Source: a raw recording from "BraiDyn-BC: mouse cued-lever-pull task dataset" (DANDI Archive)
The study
The dataset pairs wide-field calcium imaging of the mouse dorsal cortex with behavioural measurements over 15 sessions in which head-fixed mice learn to pull a lever after a tone for water. The same mice were also imaged at rest and, under anaesthesia, during sensory stimulation.

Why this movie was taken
It is one of many recordings, a resting-state one from before the first training day, not chosen for what it shows. Female VG1-GC#109 (VGluT1-Cre::Ai162, 116 days) is awake; no tones or rewards, lever free to pull. GCaMP6s in excitatory neurons, seen through the intact skull, reports population activity, not single cells. Olfactory bulbs top, visual cortex bottom, left hemisphere left. Left panel: blue-excited fluorescence, fixed contrast. Right panel: blue minus violet dF/F (reduces blood-flow signals; some remain on vessels) against each pixel's 25th percentile in this clip, -10.0% black to +29.8% white. Excerpt 0 to 59.4 s, 199 frames, 9 raw frames averaged in each (about 0.3 s); no scale. Sensors: lever pull and lick at 0.2 s; body movement (1 = session average) 3.3 then 1.8 in 0-4 s, 1.1 at 16-18 and 42-44 s, 1.9 at 48-50 and 54-56 s, otherwise 0.2-0.7.

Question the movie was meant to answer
How does activity across the dorsal cortex vary at rest, and does it relate to the animal's movements?

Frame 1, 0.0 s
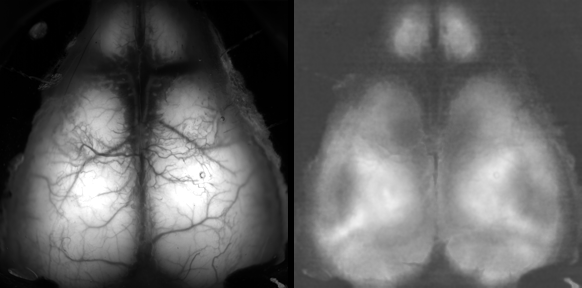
The mouse's dorsal cortex lies under intact skull, from olfactory bulbs through frontal motor and parietal somatosensory areas to visual cortex, with retrosplenial cortex along the posterior midline. VGluT1-expressing excitatory neurons carry GCaMP6s, which brightens when spiking and synaptic input raise calcium. Each point pools many cell bodies and much neuropil, and the sensor's slow decay smooths activity over about a second. Thalamic input, long-range and callosal connections, and brainstem arousal systems shape these patterns even without a task, so the recording asks how they vary at rest and with spontaneous movement.

The animal is now at its most active, with body movement about 3.3 times the session average, and most of the cortex sits above its low-activity baseline. Activity is strongest in both hemispheres over central parietal cortex, probably limb and trunk somatosensory areas, and along an oblique band behind a dimmer lateral oval, probably barrel cortex. Medial frontal cortex and the midline are weaker, so this is a patterned state, not a uniform rise. The olfactory bulbs are also elevated, perhaps through sniffing. Limb feedback, motor signals and arousal could all contribute; residual blood-flow signal may add some, and one frame cannot separate them or show what came first.

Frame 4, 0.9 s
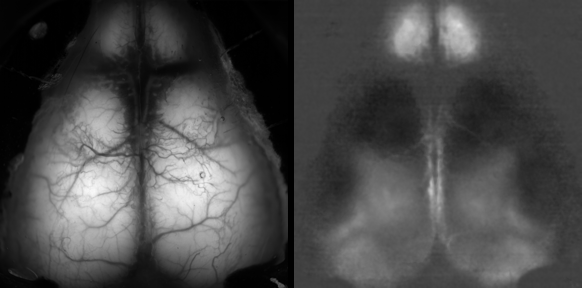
Excitatory activity is collapsing across most of the dorsal cortex, within about a second and nearly symmetrically, around a lever pull and a lick that the sensors register at 0.2 s. Frontal motor and lateral cortex fade first and end below their low-activity baseline, while parietal somatosensory and visual areas fall but stay above it. The populations probably lost a shared drive at the end of a burst linked to that action, its arousal or its limb and mouth feedback. GCaMP6s lags spiking, so firing probably dropped before or early in this decline. Body movement is averaged over 2 s, so it cannot show whether the animal had already stopped.

The olfactory bulbs brighten instead, so this is not a global loss of signal; continued sniffing may drive them, though breathing was not measured. Paired streaks appear within 0.3 s along the midline, with fine branches on surface vessels. Violet-excited light rises there along with the calcium channel, so the streaks are not simply retrosplenial firing. The veins draining into the sagittal sinus probably lose blood as the animal moves, as they do in running mice (PMC11931294), or the brain shifts slightly. Blood-flow subtraction also supplies about half of the shallow frontal dip.

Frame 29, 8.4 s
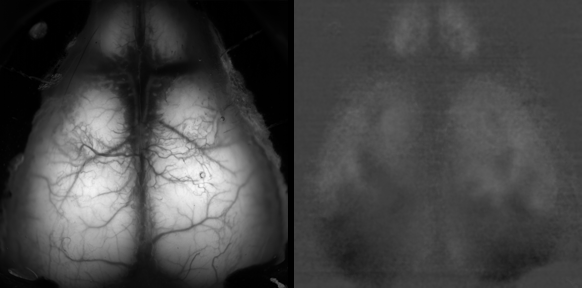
The cortex leaves the movement-linked state in steps, then keeps swinging. Parietal, band and visual populations brighten again at 1.5-1.8 s, inside the most active movement bin (0-2 s), so the fall at 0.9 s was not the end of the episode, as I suggested. By 3.3 s frontal and anterolateral cortex sink far below baseline on both sides, while the oblique band behind barrel cortex persists. Uncorrected frontal GCaMP6s fluorescence falls only about 5%; the blood-flow subtraction supplies the other half. In other head-fixed mice frontal blood volume stays flat or drops during running (PMC6893036), so reduced firing and blood volume probably share this trough. The midline streaks are gone by 2.4 s, as a vascular or motion origin would allow.

A return to or above baseline at 4.5-4.8 s gives way to a second trough at 5.4-5.7 s that takes in nearly the whole cortex, parietal areas included, before parietal cortex rebounds by 6.0 s. Movement has dropped to 0.6-0.7, so such swings need no large movement. At 6.9 s both probable barrel cortices rise with medial frontal cortex, perhaps from unmeasured whisking, and fade within 0.6 s. By 8.4 s frontal and lateral cortex sit slightly above baseline and visual cortex below it, reversing the earlier gradient. The olfactory bulbs stay bright through about 5 s, flare again at 7.2 s, then fade, outlasting the parietal response.

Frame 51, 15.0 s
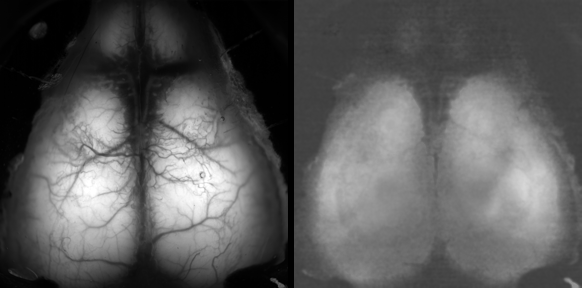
The cortex fires a series of frontal-to-barrel activations, then spreads its activity into parietal and visual areas. Medial frontal and probable barrel cortices rise together at 8.7-9.3 s and again at 10.8-11.1 s, each to about 14-15%. Between them, at 9.9-10.5 s, both fall to or below baseline as small posterior medial patches rise. Uncorrected frontal fluorescence drops in that gap while the blood-flow channel there hardly changes, so reduced firing fits better than blood volume.

Frontal cortex outlasts the second activation, beside a transient right lateral patch at 11.7 s. By 13.2 s both barrel cortices surge with medial frontal patches, and they peak at 13.8 s near 24% in barrel cortex, the strongest activity since the opening. Coupled whisker sensory and motor areas suggest a whisking bout, which was not measured. By 15.0 s the lateral peaks have eased while parietal and visual cortex have risen, probably through arousal or corticocortical spread.

Body movement averages 0.2-0.3 until 14 s and 0.7 in the next bin, so these activations do not need large movement. The olfactory bulbs flicker to about 7% at 9.3 s, then stay low, so they do not share this drive.

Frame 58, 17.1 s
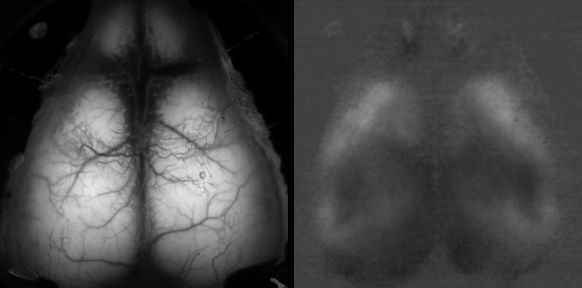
Cortical activation peaks and then collapses in a regional sequence, closely symmetrical on both sides. At 15.3 s nearly all dorsal cortex is elevated. By 15.6 s activity has concentrated in the probable limb and trunk somatosensory areas and the oblique band behind barrel cortex, the layout seen in the opening movement. This suggests body feedback joining a whisker-led or arousal-led state; body movement averages 1.1 over 16-18 s, too coarse to order the two.

Medial frontal and barrel cortex fall from about 15% at 15.3 s to just below baseline by 16.5 s, while parietal cortex fades more slowly. Uncorrected fluorescence falls as far and the blood-flow channel there is near zero, so this dip is mainly reduced firing. An anterolateral strip shows from 16.2 s and stands out at 16.8 s on both sides, probably orofacial or forelimb sensorimotor cortex, though no lick was recorded; a brief dip in the violet reference light adds about 3% to that frame.

The olfactory bulbs switch on at 15.3 s, peak at 16.2 s and fade by 17.1 s, so I was wrong that they stay outside this episode; sniffing may accompany it.

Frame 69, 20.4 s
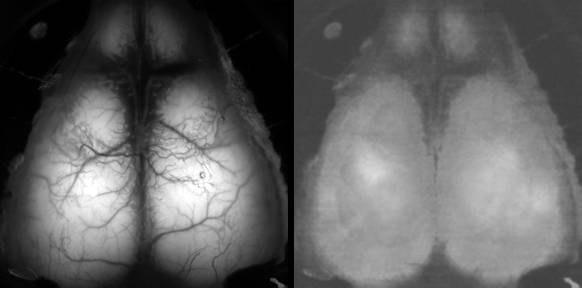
The cortex passes from its post-movement trough into short, partly lateralised local activations, then a brief cortex-wide one. The olfactory bulbs flash briefly at 17.4 s. At 18.0 s parietal and visual cortex reach their lowest level of the interval while the anterolateral strip persists. At 18.3 s a posterolateral patch, probably secondary somatosensory or auditory-related cortex, lights up more strongly on the left, beside a small left medial frontal patch. The strip stays bright to 19.5 s, but by 19.8 s it is gone, and a left parietal focus, probably limb somatosensory cortex, stands out against dim lateral cortex. One-sided limb feedback or a shift in posture could drive it, despite low recorded movement.

At 20.4 s this focus continues, with broader right parietal activity, within an abrupt rise across nearly all cortex. Non-neural material outside the brain brightens too, because the violet reference light has dimmed, which adds roughly 4% everywhere. Uncorrected GCaMP6s fluorescence itself stands 9-17% above baseline from frontal to visual cortex, so most of the rise is a genuine, widely shared activation. A burst of arousal could produce it, though recorded movement averages only 0.4.

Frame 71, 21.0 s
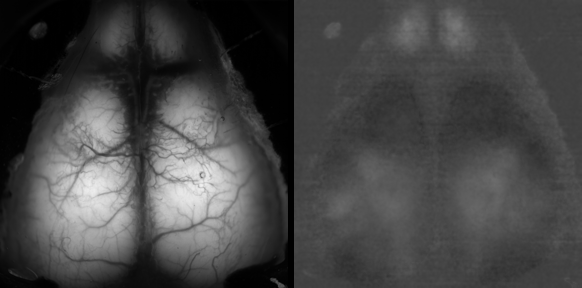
The cortex-wide activation ends within 0.6 s, leaving a more bilateral parietal network. At 20.7 s the left limb somatosensory focus weakens while a matching focus stands out on the right; by 21.0 s both parietal fields are only modestly active. Callosal coupling or shared thalamic or body input could balance the two sides, though the right focus may have been masked by the broad rise at 20.4 s. Material outside the brain stays almost as bright throughout, so changing light cannot explain the fall. Uncorrected parietal GCaMP6s fluorescence drops from about 16% to near baseline, which suggests that firing stopped abruptly.

Frontal cortex, anterolateral cortex and lateral visual cortex end near or slightly below baseline. The dimmed violet light still lifts every area by about 3%, so their true deficit is deeper; uncorrected frontal fluorescence is about 4% down, which fits reduced firing. The left posterolateral patch seen at 18.3 s returns faintly, suggesting that population is recruited again. The olfactory bulbs remain elevated as the cortex dims, consistent with their own drive, perhaps sniffing. Recorded body movement stays low.

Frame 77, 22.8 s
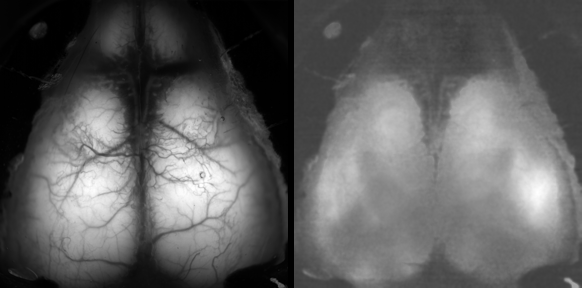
The cortex swings from a parietal trough into another strong whisker-type activation, this time lopsided. The limb and trunk somatosensory fields fade by 21.6 s, and by 21.9 s both hemispheres sit below baseline from central parietal toward lateral cortex, more deeply on the right. Frontal cortex leads the recovery at 22.2 s while that trough persists. Within the next 0.3 s medial frontal and probable barrel cortices surge; the right barrel field jumps from near or below baseline to the strongest signal and still dominates at 22.8 s, while limb and trunk cortex lags.

This pairing repeats 13.8 s, supporting a recurring sensorimotor network. The right bias could reflect stronger left-whisker input, since whisker pathways cross, or a local difference in excitability; whiskers were not recorded. So steep a rise favours neural calcium over slow blood-volume change. Dimmed violet reference light lifts all areas by about 5% through both trough and surge, so the trough is deeper than it looks and the surge is not a light change; the olfactory bulbs fade meanwhile. Recorded body movement stays low, so a large cortical event again occurs without gross movement.

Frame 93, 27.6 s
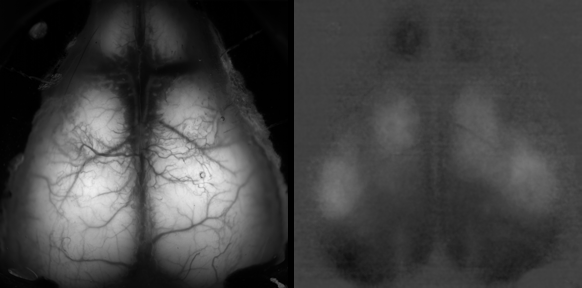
The whisker-type network fires in repeated bouts, then settles while posterior cortex sinks. The first surge ends by 23.4-23.7 s, when the right barrel field has dropped close to its surroundings and only a left posterolateral patch stands out. By 24.0-24.3 s both probable barrel cortices and medial frontal cortex reactivate together, almost equally on the two sides, and remain strong at 25.2 s. After a dip at 25.8 s a third bout peaks at 26.4 s, with medial frontal cortex at its strongest so far (about 24%) and barrel cortex now stronger on the left. The right bias at 22.8 s was therefore transient, which argues against a fixed difference in excitability and fits changing whisker input or internal drive, although whiskers were not recorded.

By 26.7 s the barrel peaks have eased, with activity on the right extending forward along lateral cortex, while visual cortex falls below baseline. A left-dominant barrel rebound follows at 27.0 s, and at 27.6 s weak barrel and medial frontal patches outlast a posterior trough. Uncorrected visual fluorescence falls about 3% with little change in the blood-flow channel, so reduced visual firing explains most of it. Olfactory bulbs also dip, again uncoupled from this network, and gross movement stays low.

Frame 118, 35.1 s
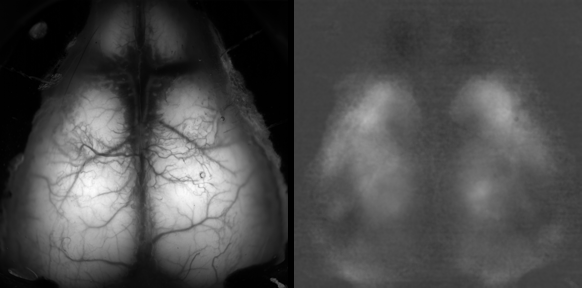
The excitatory network falls silent briefly, fires a cluster of whisker-type bouts, then switches to another sensorimotor pattern. The weak patches of 27.6 s have almost gone by 27.9-28.2 s. At 28.5 s medial frontal and probable barrel cortices reactivate, the left barrel field first, and by 28.8-29.1 s frontal, anterolateral and barrel cortex are strongly active on both sides while most posterior cortex lags. Weaker bouts with the same pairing follow at 30.0, 30.6 and 31.5 s, the last joined by small visual patches. Around 32.7-33.6 s barrel cortex lies near baseline, anterolateral cortex lights briefly and the right posterolateral region dims. In other awake mice frontal, lateral somatosensory and visual cortex also fluctuate most strongly at rest, not all of it tied to overt behaviour (PMC10592480).

Barrel and medial frontal cortex reactivate together by 33.9 s, peaking on the right at 34.2 s. By 35.1 s barrel cortex has dimmed while anterolateral frontal cortex and parietal fields, probably limb somatosensory, take over, with a compact focus on the right. Neighbouring areas changing in opposite directions fits a shift between neural populations better than a light change. Orofacial or postural movement might drive it, but gross movement stays low, with no lick or lever pull. The olfactory bulbs stay near baseline throughout.

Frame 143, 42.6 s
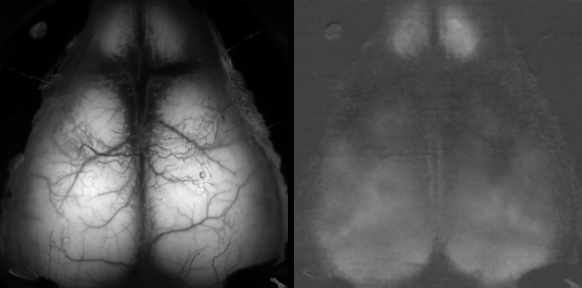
The cortex repeats its whisker-type activation twice, then gives way to a pattern seen during earlier movement. Medial frontal and probable barrel cortices surge at 35.7 s and again at 36.6-36.9 s, when barrel cortex reaches 29% on both sides. Dimmed violet reference light, which also brightens material outside the brain, supplies about 6% of that; the rest makes this one of the strongest barrel activations so far, without gross movement. At 36.3 s, between the peaks, only frontal cortex and a small right parietal focus rise clearly above the light change. By 37.5 s activity occupies an anterolateral-to-posterolateral strip on both sides, probably orofacial, forelimb and lateral somatosensory cortex. By 39.0 s it has faded, with parietal troughs deepest on the right.

The left barrel field leads the next surge at 39.3 s, and both sides peak with medial frontal cortex at 40.5 s. At 41.4 s the barrel activity has spread backward while visual cortex and the bulbs dip. By 42.6 s this network has collapsed: visual cortex and the band behind barrel cortex are active, the bulbs are bright and faint midline streaks return, resembling 0.9 s. Movement averages 1.1 over 42-44 s, so a body- and sniff-linked state probably replaces the whisker-type one. As at 13.8 s, the surge precedes this movement bin, but others did not, so it is no reliable trigger.

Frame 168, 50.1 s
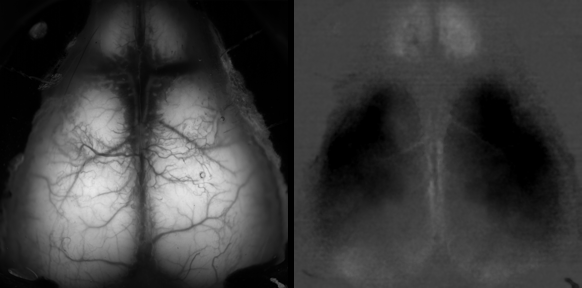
The movement layout returns in full: at 42.9-43.2 s limb and trunk somatosensory cortex (about 17%), the oblique band and visual cortex (about 22%) are active together inside the 42-44 s movement bin (1.1), with the olfactory bulbs at their local peak. Visual populations outlast the rest, most sharply in a right posterior focus at 43.5-43.8 s, through arousal or self-generated visual input, neither measured. By 44.1 s frontal and lateral cortex lie far below baseline. Uncorrected fluorescence there is itself 5-8% down with little blood-flow change, so this is mainly reduced firing. Weaker visual activity persists through 46.2 s as anterolateral frontal cortex recovers.

Parietal and visual cortex rise again from 46.5 s, joined by medial frontal and barrel fields by 47.4-47.7 s, although dimmed violet light adds about 5%. This build precedes the 48-50 s movement bin (1.9). Midline streaks flare at 48.3-48.6 s in both channels, so vessels or brain position are responding to movement. By 48.9 s the parietal fields and oblique band remain and the bulbs peak, again the movement layout, perhaps from limb feedback and sniffing.

By 50.1 s frontal-to-barrel cortex falls far below baseline, as at 3.3 s. Here uncorrected fluorescence is only 1-3% down and the blood-flow channel supplies most of the depth, with some reduced firing possible.

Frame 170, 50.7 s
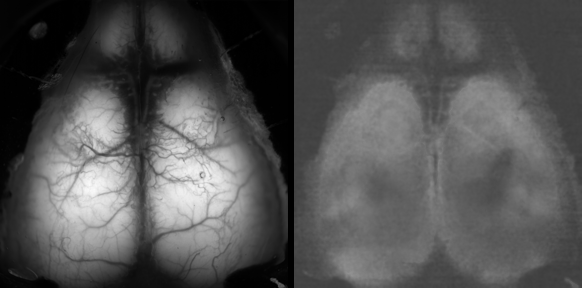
Frontal cortex leads a rapid escape from the post-movement trough, and most of the dorsal cortex follows. By 50.4 s frontal populations on both sides have partly recovered while barrel and adjacent parietal cortex stay well below baseline and visual cortex dims slightly. These opposite changes fit a shift in neural activity better than a light change.

By 50.7 s nearly all cortex is above baseline, most strongly in frontal and anterolateral areas, with posterolateral patches and a left visual focus, while limb and trunk cortex lags. Renewed arousal or frontal-to-sensory drive could explain this, as movement is low again from 50 s. Uncorrected frontal fluorescence climbs by about 15% while the blood-flow channel hardly moves and material outside the brain barely changes, so the rebound is a burst of firing. It starts from a level that the blood-flow offset made look lower than it was. The olfactory bulbs hold steady near 5%, so they do not take part. Midline streaks persist, consistent with a vascular after-effect of the 48-50 s movement.

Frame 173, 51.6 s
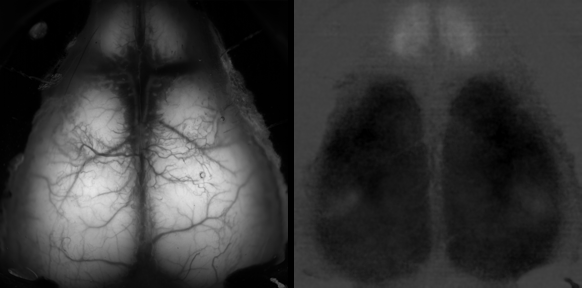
The dorsal cortex's recovery lasts less than a second before excitatory activity collapses almost symmetrically, to a cortex-wide trough as deep as the one at 5.7 s. Most areas fall toward baseline by 51.0 s, but small posterolateral populations, probably secondary somatosensory or auditory-related cortex, hold out. The right one forms a compact peak then, and both remain faintly visible at 51.6 s, when frontal and lateral cortex are darkest. Local input may sustain these patches while the rest of the network loses its shared drive.

The swing from trough to activation to trough within about 1.5 s, with low recorded movement, resembles the slow, synchronised fluctuations known from quiet wakefulness. Uncorrected fluorescence is itself 3-6% below baseline in every region, including visual cortex, and the blood-flow channel has changed little since 50.7 s. Reduced firing therefore drives this fall, while a standing blood-volume offset after the 48-50 s movement deepens it. Material outside the brain hardly changes and the olfactory bulbs brighten by 51.0 s, so dimmer excitation cannot explain it.

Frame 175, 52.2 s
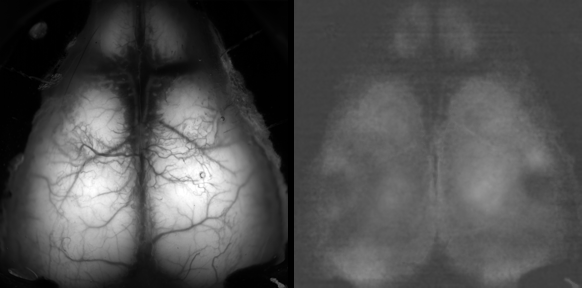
The cortex swings out of this deep trough within 0.6 s, this time recovering from the midline and posterior side first. By 51.9 s medial cortex and left posterior visual cortex have regained much of their signal, while frontolateral and probable barrel cortex stay dark on both sides. By 52.2 s nearly all cortex is above baseline, led by the right limb and trunk somatosensory field, with a weaker left counterpart, far-lateral patches and posterior visual cortex. At 50.7 s frontal cortex led and this parietal field lagged, so the shared drive probably enters through different networks from one cycle to the next.

A second rebound about 1.5 s after the first supports a slow synchronised fluctuation, and its speed makes blood volume an unlikely main cause of the 51.6 s trough. Material outside the brain does not brighten and the olfactory bulbs fade, which argues against a light change. Low recorded movement leaves a postural shift possible behind the right bias; sharper paired midline streaks hint at slight brain motion or emptying veins.

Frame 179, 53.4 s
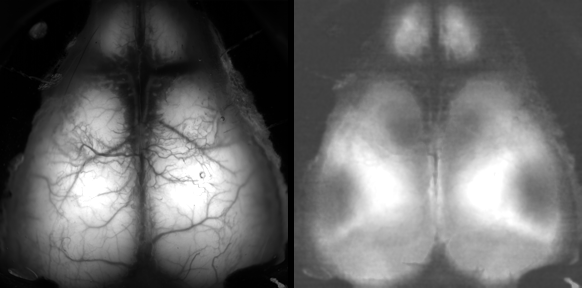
Excitatory populations build within about a second into the movement layout, now at one of its strongest expressions. Frontal and anterolateral cortex rise first, by 52.5 s, with a right parietal focus, as visual cortex fades. By 52.8 s both limb and trunk somatosensory fields have passed 20%. At 53.4 s they reach the top of the dF/F range, joined by the oblique band, while medial frontal and probable barrel cortex stay comparatively low. Blood-flow subtraction adds about 7% to that parietal peak; uncorrected fluorescence, about 22%, roughly matches 0.0 and 15.6 s. The olfactory bulbs brighten alongside, perhaps with sniffing.

Midline streaks flare at 52.8 s and fade as parietal activity grows. Violet-excited light rises there by about 21% within 0.3 s, beside 47% in the calcium channel, so they are not simply retrosplenial firing. The large draining veins lose blood early in running mice (PMC11931294), and the brain could also press upward against the skull. Bracing or a brief movement may therefore have begun, although movement averages low until the 54-56 s bin (1.9).

The rebound I treated at 52.2 s as a quiet-wakefulness fluctuation may have been this episode's onset.

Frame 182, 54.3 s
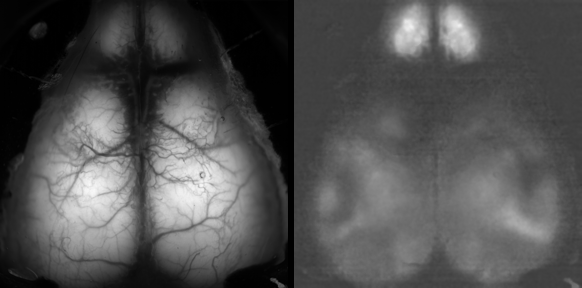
The movement-type activation shuts down in under a second, in regional order and nearly symmetrically. Medial frontal and probable barrel cortices sink to baseline by 54.0 s, while limb and trunk somatosensory cortex and the oblique band fade more slowly from their higher peak. By 54.3 s limb and trunk cortex has lost about two thirds of its peak and the band stands out, stronger on the right. Firing probably stopped abruptly around the peak, leaving GCaMP6s to decay. The olfactory bulbs brighten further, to about 20%, which argues against dimmer excitation and fits continued sniffing.

As parietal activity falls, medial frontal and barrel cortices begin to recover at 54.3 s, mainly as paired patches on the left. This faint pairing suggests the whisker-type network is re-engaging, perhaps with right-whisker input.

The parietal peak precedes the 54-56 s movement bin, so feedback from the movement recorded there cannot have caused it; bracing, motor preparation or a small earlier movement remain possible.

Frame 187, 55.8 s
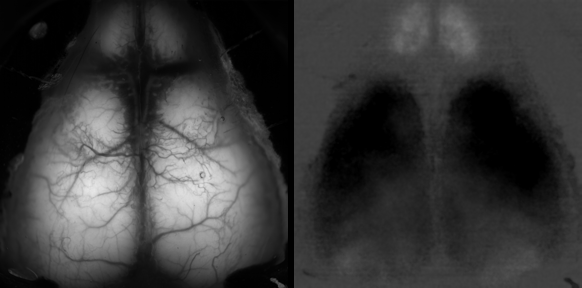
Parietal and visual populations fire one more burst before the dorsal cortex drops into a trough, so the shutdown I described at 54.3 s was only a pause. By 54.6 s limb and trunk somatosensory cortex, the oblique band and visual cortex have brightened on both sides, fitting renewed body feedback or arousal in the 54-56 s movement bin. The olfactory bulbs peak with them at about 22%. The left frontal patch fades, so the whisker-type network did not re-engage as I suggested.

Frontal cortex sinks below baseline by 54.9 s and barrel cortex by 55.2 s, and frontal cortex reaches the bottom of the dF/F range by 55.5 s. Parietal cortex follows, while visual patches last longest, nearly gone by 55.8 s. The sequence repeats 3.3 and 50.1 s. In frontal cortex uncorrected fluorescence is about 5% down and the blood-flow channel about 5% up, so reduced firing and lower blood absorption share the trough. That is the opposite of vasodilation and fits frontal cortex losing blood volume in running mice (PMC6893036). Olfactory bulbs fade from 54.9 s but stay elevated, and material outside the brain stays steady, excluding dimmer light.

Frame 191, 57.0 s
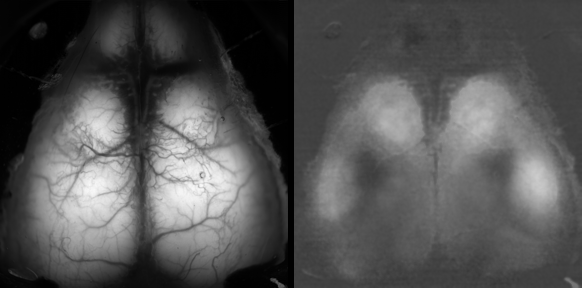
Excitatory populations climb out of the trough medially first, then fire a strong whisker-type activation. Frontal-to-barrel cortex stays near the bottom of the dF/F range through 56.1 s. Medial frontal cortex then recovers at 56.4 s and medial parietal cortex joins by 56.7 s, while lateral cortex remains dark. By 57.0 s both medial frontal areas and probable barrel cortices surge, with barrel cortex strongest on the right, while limb and trunk cortex stays near baseline.

The frontal lead repeats 22.2-22.8 s, so frontal drive or a shared thalamic or arousal input could restart this network; whisking was not measured. During whisking in other awake mice, thalamic and secondary somatosensory inputs, not whisker motor cortex axons, drive barrel cortex (PMC10860602), which favours a shared input here. The right bias also repeats 22.8 s, but the left field led at 28.5 and 39.3 s, so it changes side between bouts rather than marking a lasting hemispheric difference. Barrel cortex's jump within 0.3 s is too fast for blood volume alone. The olfactory bulbs fade and gross movement is low from 56 s, so this state again separates from the movement- and perhaps sniff-linked one.

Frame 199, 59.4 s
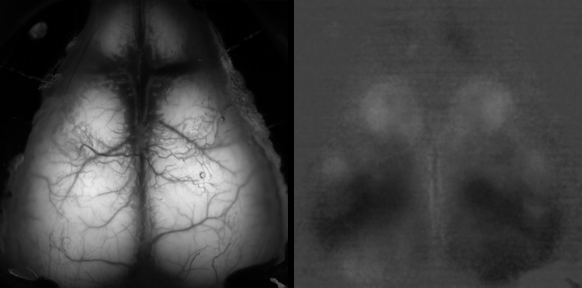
Excitatory populations carry the whisker-type activation to its peak, then shut down, leaving frontal cortex active longest. By 57.3 s the left barrel field has overtaken the right and nearly all cortex is elevated. Uncorrected barrel fluorescence reaches about 30%, the strongest of the minute, while material outside the brain stays steady, so this is a neural surge. The olfactory bulbs stay low until a weak rise at 57.6-58.2 s.

By 58.5 s most cortex is below baseline except paired anterolateral frontal patches; frontal cortex flares again at 58.8 s. At 59.1 s a left visual patch flares briefly as a trough settles over posterior parietal cortex and the oblique band, persisting at 59.4 s: almost the inverse of the movement layout. Uncorrected limb and trunk fluorescence is scarcely below baseline then, so blood-flow error supplies most of the parietal dip.

With recorded movement low, the minute ends supporting a partial link: olfactory bulb activity, and less closely the parietal layout, accompany movement, while whisker-type surges recur without gross movement.

